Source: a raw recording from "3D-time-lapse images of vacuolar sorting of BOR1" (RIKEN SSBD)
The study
BOR1 is a plasma-membrane borate exporter of Arabidopsis roots. The authors ask whether the adaptor complexes AP-3 and AP-4 take part in its intracellular transport when boron supply rises, comparing wild-type controls with ap3 and ap4 subunit mutants.

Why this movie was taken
It is a wild-type control (normal AP complexes, transgene in bor1-1) for the mutant series. It shows root epidermis of a living 4-day-old seedling expressing BOR1-GFP from the BOR1 promoter without its 5'UTR, which mediates boron-dependent translational repression. The seedling was moved from 0.5 to 100 uM boric acid at time 0, before the first frame. Left: BOR1-GFP, grey. Right: same field, BOR1-GFP green and a membrane and endocytosis dye magenta (FM4-64, inferred from a companion series; staining time unknown). Single confocal plane, 23 C; each panel 160 um wide, 0.268 um per pixel. Nine frames, nominally 3, 15, 30, 45, 60, 75, 90, 105 and 120 min; frames 6 and 8 (75 and 105 min) are black placeholders. Each is a separate, refocused, unaligned snapshot, so position, tilt and focal plane can jump and single puncta cannot be followed. Laser power, gain and display contrast are fixed; no bleach correction. Images are lightly smoothed and shrunk; brightness is not comparable between movies.

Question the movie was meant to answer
Where is BOR1-GFP in wild-type root epidermal cells after the shift to higher boron, and does its distribution or signal change over two hours?

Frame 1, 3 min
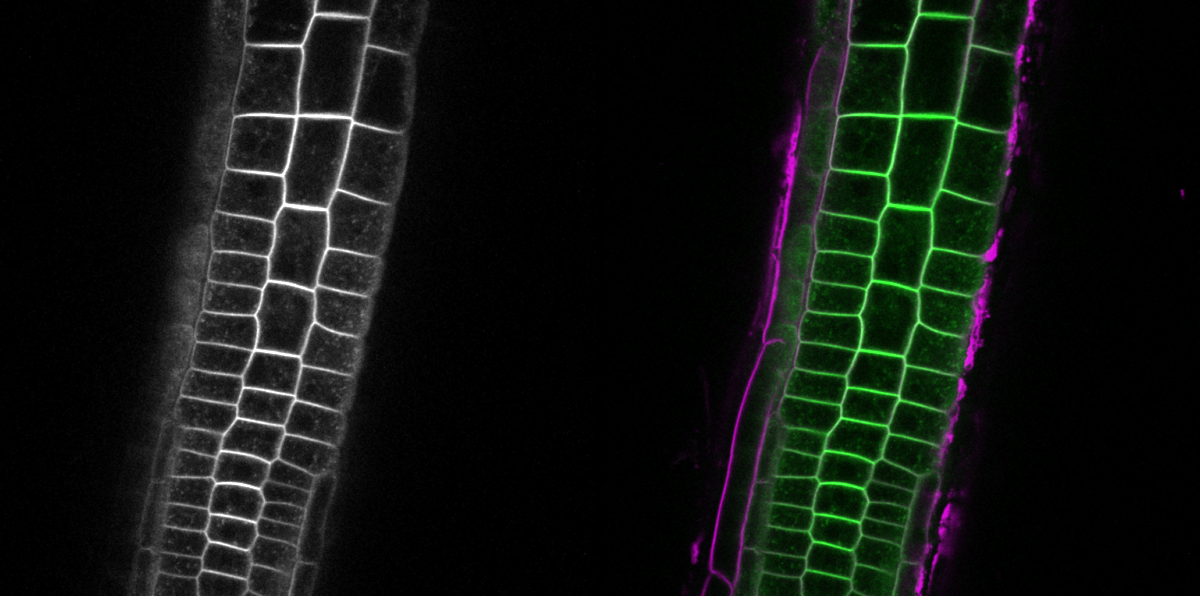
This is the growing end of a root, where epidermal files run from short meristematic cells near the tip to longer cells shootward that are starting to expand. BOR1 exports borate across the plasma membrane. In earlier work, scarce boron keeps it there, cycling through endosomes and enriched on the stele-facing side, to load boron inward. High boron triggers its ubiquitination, endocytosis and sorting through multivesicular bodies to the vacuole for degradation, which guards against toxicity [PMC8136889]. Because this transgene lacks the 5'UTR, boron should not strongly repress its translation, so a falling signal would mainly report protein turnover, while synthesis continues. The movie sets the wild-type course against which AP-3 and AP-4 mutants are judged.

At 3 min the cells still look boron-limited: BOR1-GFP sharply outlines nearly every epidermal cell, strongest in the central file of longer cells, probably a non-hair file, and stronger shootward than in the shortest cells. Faint cytoplasmic puncta, clearest in the shorter flanking cells, are probably trans-Golgi network or endosomes carrying BOR1 in normal traffic; a very early response cannot be excluded. This surface-parallel plane does not test inner-outer polarity. The outermost cells, likely lateral root cap, show only diffuse weak GFP. FM4-64 is brightest on these outer surfaces but already labels the plasma membranes of all three epidermal files, side walls more than cross-walls. Very little dye is yet inside the cells, so any that appears in puncta later will report endocytosis.

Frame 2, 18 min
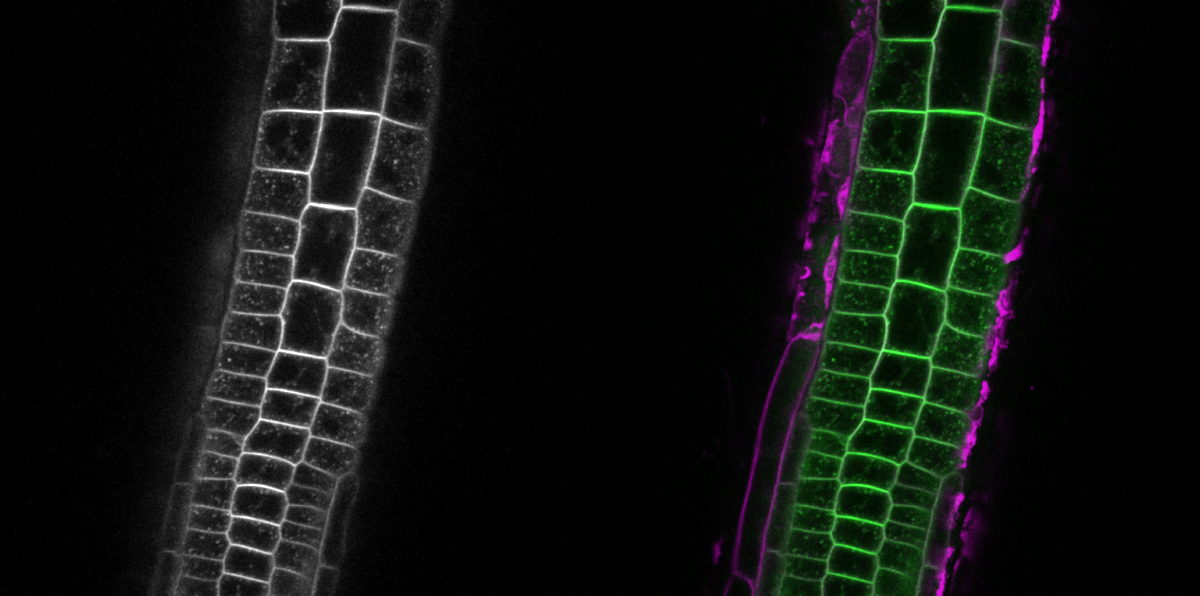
By about 15 min after the boron shift, epidermal cells hold more BOR1-GFP in small, distinct cytoplasmic puncta, brightest and most numerous in the two flanking files. This fits boron-triggered endocytosis delivering BOR1 to the trans-Golgi network/early endosomes and perhaps multivesicular bodies. FM4-64 supports an endocytic link: it has now entered the epidermal cells as weak cytoplasmic spots, and about 70% of the brightest BOR1 puncta carry it, against some 16% expected by chance. BOR1 is therefore largely in compartments that dye from the cell surface has reached, most simply early endosomes, although some BOR1 there could be newly made. A refocused plane could contribute to the gain in puncta, but it appears in many cells of both files. The plasma membrane still carries strong BOR1-GFP, down only about a fifth on many flanking cross-walls and side walls, so only part of the pool has probably moved. Central-file cells show few puncta around dark interiors, probably large vacuoles or nuclei that leave little cytoplasm in this plane.

Outside the epidermis, several probable lateral root cap cells have lost their diffuse GFP, and FM4-64 now marks shrunken, irregular contents. They have probably lost membrane integrity. Root cap cells normally die near this zone in Arabidopsis [PMC7615778], though handling damage is possible; this need not be a boron response.

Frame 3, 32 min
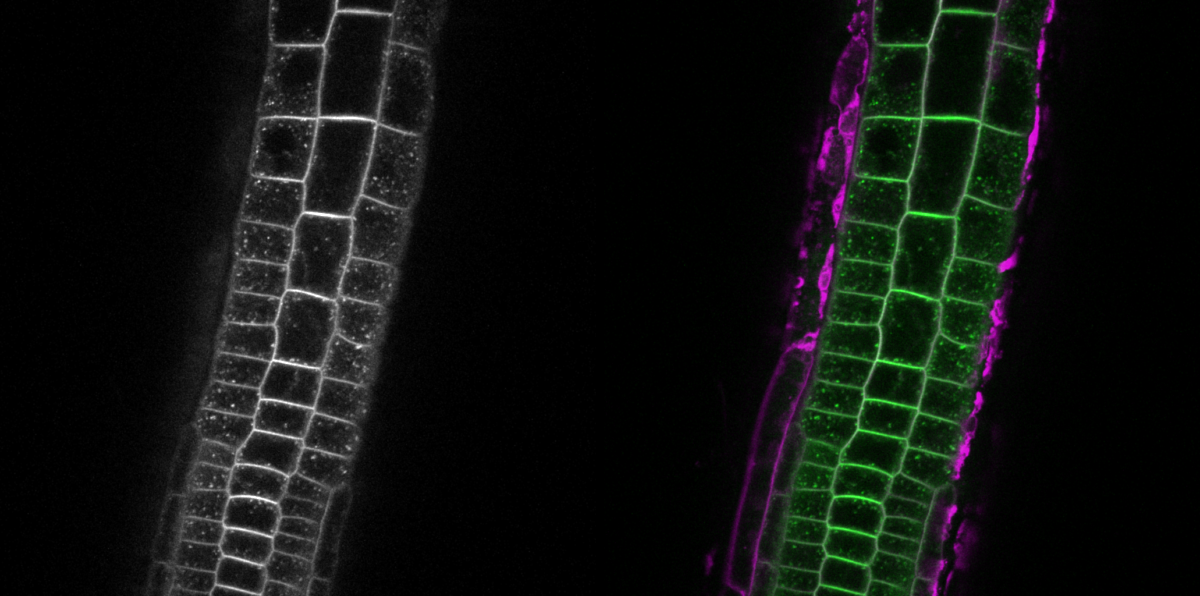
BOR1 continues to shift from the plasma membrane into internal compartments. By about 30 min, the flanking epidermal cells hold brighter, more discrete BOR1-GFP puncta, many of them near the cell edges, and the middle central-file cells now show some too. The longer, shootward flanking cells have gained at least as much as the short meristematic cells, so the response is not led from the tip. BOR1-GFP at the plasma membrane is weaker along many side walls and flanking cross-walls, often by a quarter to a third or more since 3 min, while the central file's cross-walls stay strong, though the brightest are near the display limit, which can hide early loss. Bleaching would dim both pools, so it cannot by itself explain brighter puncta beside dimmer membranes, though refocusing may contribute; FM4-64 on the same membranes has changed little. The simplest reading is that endocytosis now outpaces recycling and new delivery, and that BOR1 is concentrating in endosomes, probably including multivesicular bodies. Dark interiors, vacuoles or nuclei, show no obvious GFP filling, so arrival in the vacuole is not shown.

About 60% of the brightest BOR1 puncta carry weak FM4-64, well above chance. Most therefore still belong to the dye-accessible endocytic system, but the dye does not separate early endosomes from multivesicular bodies.

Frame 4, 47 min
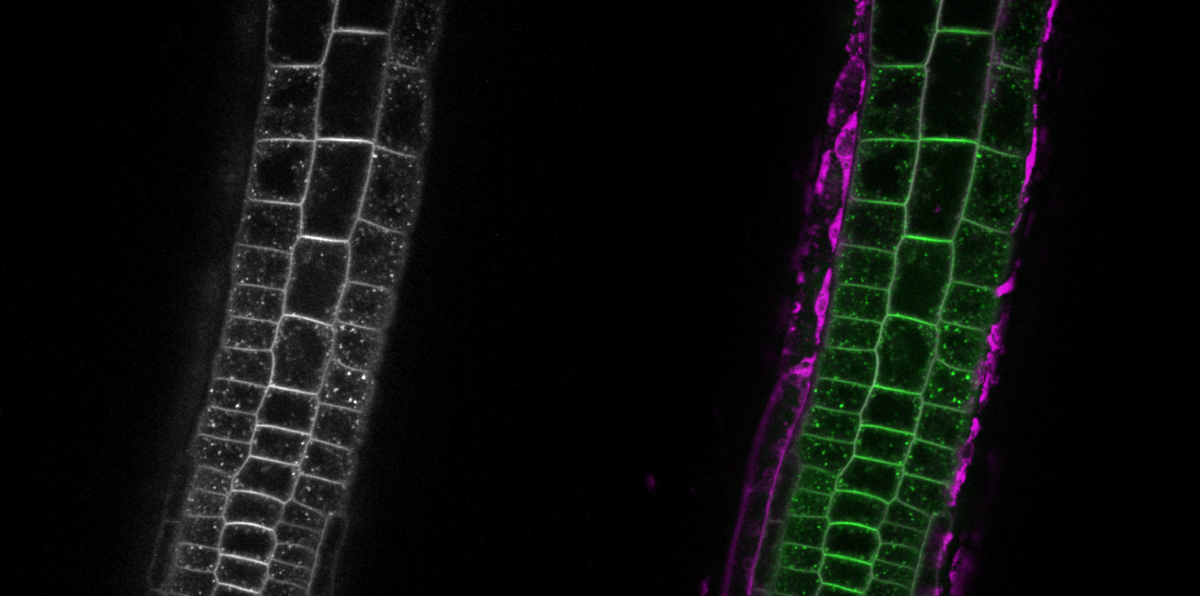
BOR1 keeps leaving the plasma membrane, and its internal pool is now concentrated in brighter, larger-looking carriers in some cells. BOR1-GFP is dimmer along most side walls and flanking cross-walls, and the central file's cross-walls, though still the strongest, are fading too. Short cells of both flanking files hold markedly bright puncta, with the brightest in a few cells of one file, while longer shootward cells keep puncta about as bright as, or slightly dimmer than, at 30 min. Bleaching or a small focus shift could account for some membrane dimming, but not readily for these brighter puncta. They are probably endosomes accumulating cargo, maturing into multivesicular bodies or clustering, and the uneven response suggests cells progress at different rates.

About 65% of the brightest puncta carry weak FM4-64, so most are still dye-accessible endosomes of early or later type. Dark interiors remain unfilled, but this does not exclude vacuolar delivery: in earlier work, BOR1-GFP accumulated visibly in vacuoles when roots were kept dark, because vacuolar GFP is relatively stable without light [PMC8136889].

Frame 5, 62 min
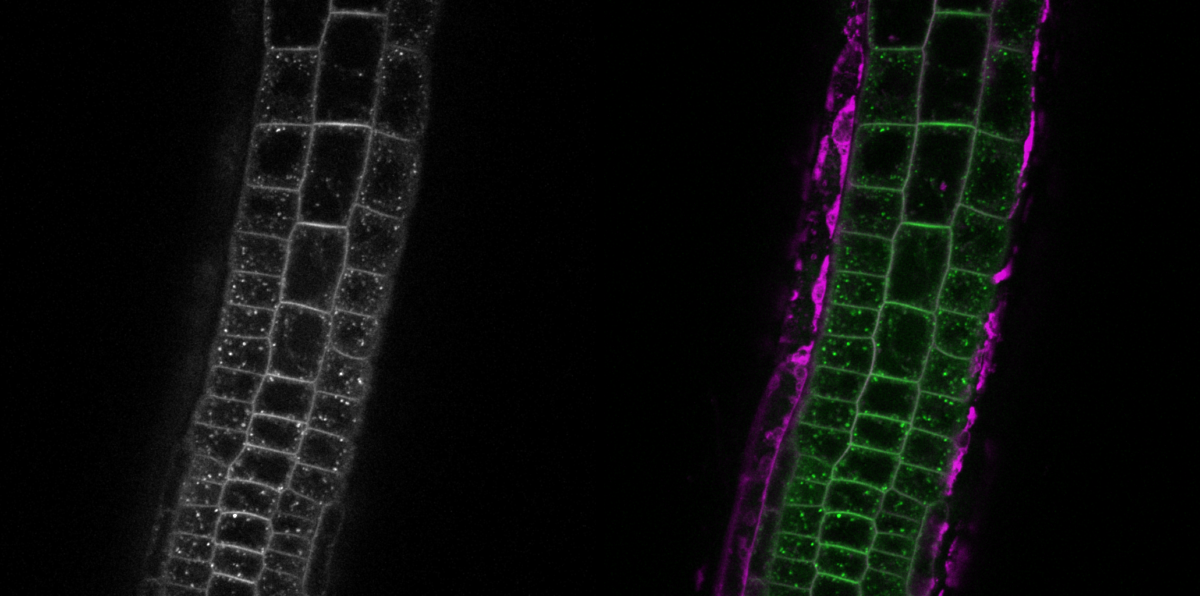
By about an hour, BOR1's internal pool is near its fullest, while the surface pool has more than halved on many walls. Bright BOR1-GFP puncta fill the short cells of both flanking files, and some meristematic central-file cells now carry bright ones too. Longer flanking cells still hold many puncta, mostly finer but little brighter or dimmer than half an hour ago. Longer cells thus reached their plateau by about 30 min, whereas short cells went on accumulating BOR1. Short cells may internalise it later, hold it longer in multivesicular bodies or endosome clusters, or simply have more cytoplasm in this plane.

The plasma membrane keeps losing BOR1-GFP: flanking cross-walls are thinner and dimmer, and side walls look more dye-dominated. FM4-64 on these membranes has itself dimmed by about a quarter to a half, so this reflects a larger loss of BOR1-GFP, not dye gain. Central-file cross-walls remain the strongest, but away from the longest cells they have lost at least half their signal, a share no smaller than their neighbours', which points to a larger starting pool more than to slower removal.

Fewer of the brightest puncta, about half, now carry FM4-64. BOR1 may be passing into later compartments with less dye, though the dye is faint. Dark interiors stay unfilled, so vacuolar degradation remains inferred.

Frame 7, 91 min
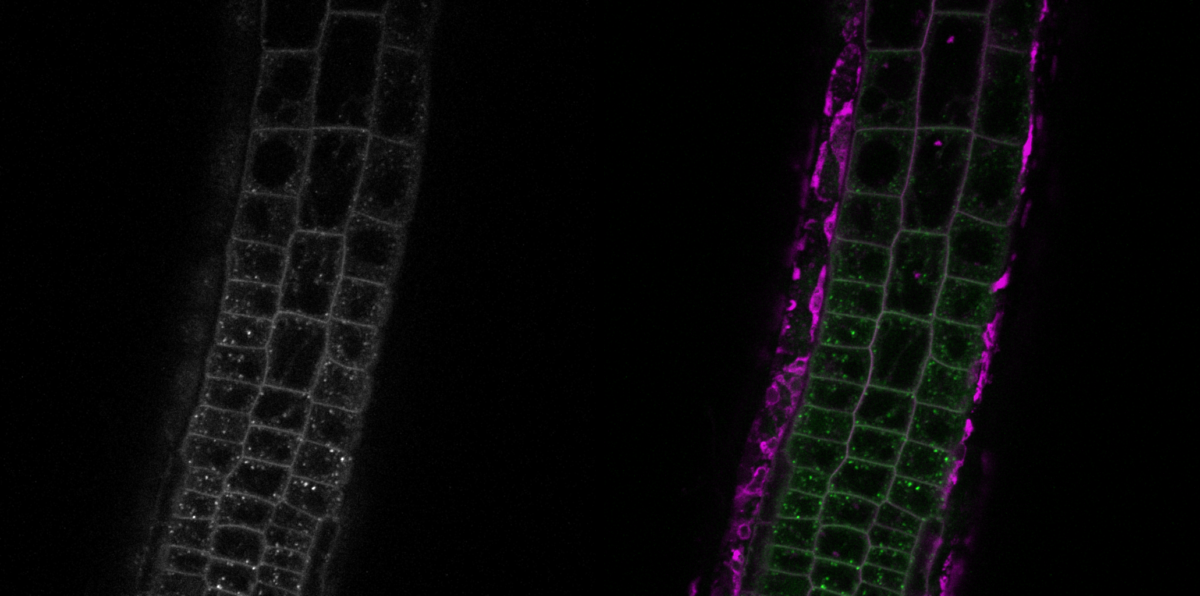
BOR1 has moved from redistribution toward net loss: the epidermis now has less BOR1-GFP at both the plasma membrane and in puncta. The central file's cross-walls, prominent at 62 min, have faded almost to the level of neighbouring walls. The loss is strongest shootward. Longer cells keep only faint, fine puncta and thin membrane lines, while some short meristematic cells still hold bright puncta and now have the brighter membranes, reversing the gradient seen at 3 min. Removal, probably by vacuolar degradation, now seems to outpace synthesis and delivery. Bleaching and refocusing may contribute, but uniform bleaching would not selectively flatten the cross-wall contrast or reverse the shoot-to-tip gradient, and FM4-64 on the same membranes has fallen far less than BOR1-GFP.

The central cross-walls were therefore not exempt from removal; they probably began with a larger pool. Longer cells had filled with bright puncta by about 30 min and have now emptied first, so they run ahead of the short cells, perhaps because expanding cells clear BOR1 to the vacuole faster or make less of it. About half of the brightest puncta still carry weak FM4-64. A few brighter FM4-64 bodies inside central cells, the first already visible at 47 min, lack obvious GFP, so they are not the main BOR1 compartments.

Outside the epidermis, further lateral root cap cells nearer the tip have collapsed into strongly FM4-64-stained remnants, probably dying.

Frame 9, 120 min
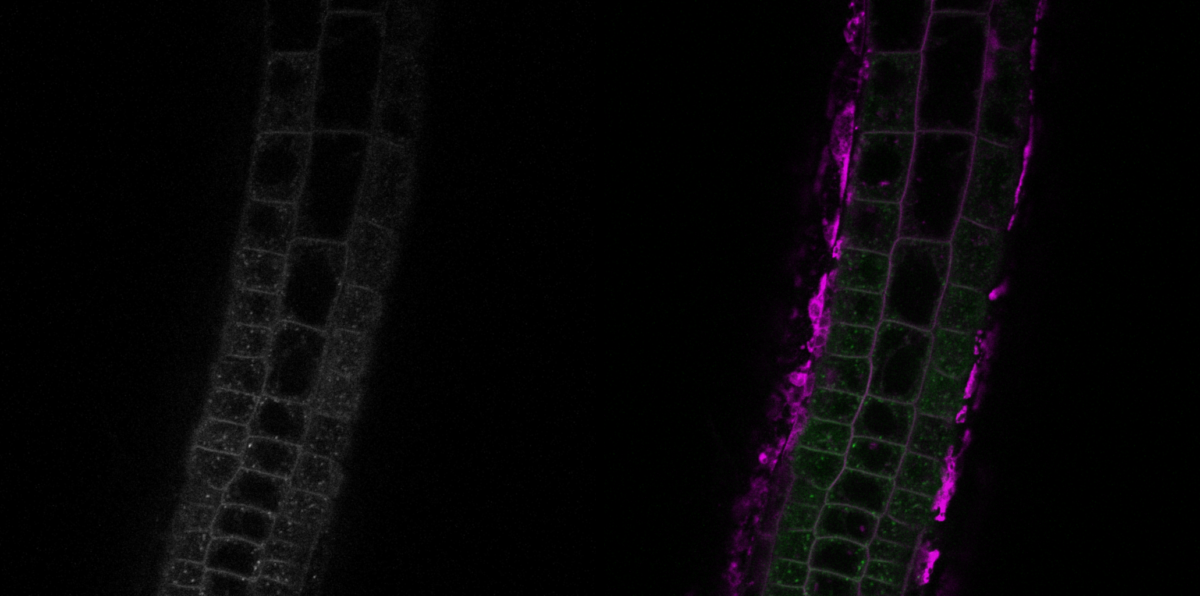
By two hours, BOR1 is being depleted from both pools: the bright puncta that short meristematic cells still held at 91 min have mostly gone, leaving fewer, finer BOR1-GFP spots, and the plasma membrane has dimmed again. Probably endosomes are passing BOR1 to the vacuole faster than the shrinking surface pool and new synthesis refill them. FM4-64 on most side walls has changed little since 91 min while BOR1-GFP there has fallen by roughly a quarter to a half, so a shifted plane alone does not explain the loss; bleaching of GFP is harder to exclude. One flanking file is an exception: its hazy cross-walls and cytoplasm suggest a grazing section.

Removal is incomplete. Total BOR1-GFP in the field is about a fifth of its 3 min level, and what remains is greater in short cells than in longer ones. Cross-walls, including the central file's, keep thin BOR1-GFP lines, while side walls between files are dominated by FM4-64; residual BOR1 may reflect continuing synthesis. Some of the remaining puncta still carry weak FM4-64, but the brighter FM4-64 bodies inside cells lack clear GFP, and dark interiors stay unfilled.

Overall, wild-type BOR1 goes from plasma membrane to partly dye-accessible puncta, then declines, first in longer cells. Vacuolar degradation fits this, but the movie does not show it directly.

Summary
BOR1 exports borate across the plasma membrane. In earlier work, high boron triggers its ubiquitination, endocytosis and vacuolar degradation, which guards against toxicity [PMC8136889]. At 3 min, BOR1-GFP sharply outlined epidermal cells, most strongly in the central file, with faint puncta; FM4-64 labelled all epidermal membranes but had barely entered the cells. By 18 to 32 min, cytoplasmic puncta had become more numerous and brighter while many membranes dimmed, which fits endocytosis outpacing recycling and delivery. About 60 to 70% of the brightest puncta carried weak FM4-64, against some 16% by chance, linking them to the endocytic pathway. At 47 to 62 min, short cells of both flanking files held the brightest puncta, probably multivesicular bodies or endosome clusters, membranes dimmed further, and by 62 min only about half of the puncta carried dye. By 91 min, BOR1-GFP had fallen at membranes and in most puncta, most strongly in longer cells, and the central file's strong cross-walls were nearly level with their neighbours. At 120 min, thin membrane lines and fine puncta remained. Because the transgene lacks the 5'UTR, translational repression should contribute little, so net protein removal is the likeliest main cause of the decline. Dark interiors, vacuoles or nuclei, never filled with GFP, so degradation in vacuoles is inferred.

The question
The movie answers largely. Distribution clearly changes: BOR1-GFP is mainly at the plasma membrane at 3 min, then shared between membrane and puncta by 32 to 62 min. Brighter puncta beside dimmer membranes at 32 and 47 min are the strongest evidence, because bleaching alone cannot produce them. Total visible signal falls to about a third by 91 min and a fifth by 120 min. Membrane FM4-64 falls much less, and BOR1-GFP loss differs several-fold between walls, so refocusing or uniform bleaching cannot account for all of it, but the exact protein loss is uncertain. Earlier work found about 19% of root-tip BOR1-GFP left after 3 h in 100 uM boron [PMC8136889]. The puncta are partly dye-accessible endosomes, but early and late types are not separated, and vacuolar arrival is not shown. With one root and no constant-low-boron control here, boron dependence rests on earlier work, and the role of AP-3 or AP-4 requires the mutant movies.

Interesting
1. Central-file cross-walls start brightest, stay above neighbouring membranes until 62 min, then level off by 91 min. Away from the longest cells they lose at least as large a share as their neighbours, which favours a larger starting pool over slower endocytosis, though the brightest walls reach the display limit early. The pattern is fairly certain, the cause is not. Test it with photoconvertible BOR1 and cell-fate markers, measuring removal and delivery separately on each wall.

2. Longer flanking cells fill with bright puncta by 32 min and are nearly empty by 91 min, whereas short meristematic cells peak at 47 to 62 min and still hold bright puncta at 91 min. Endosome maturation, vacuolar transfer or synthesis may differ with developmental stage. Confidence is moderate, since focal plane and cytoplasmic volume differ. Test with z-stacks and markers for trans-Golgi network and multivesicular bodies.

3. Lateral root cap cells lose GFP and become FM4-64-filled remnants, by 18 min shootward and later nearer the tip. This may be normal programmed death, which in other work turns a live cap cell into a corpse within minutes [PMC7615778], or boron-related or handling damage. In the ap3b-1 root given the same boron shift, several cap cells kept intact outlines to 120 min, so collapse is not an obligatory response to boron, though genotype and position differ. Test with viability dyes and death reporters in mock-transferred and unhandled seedlings.

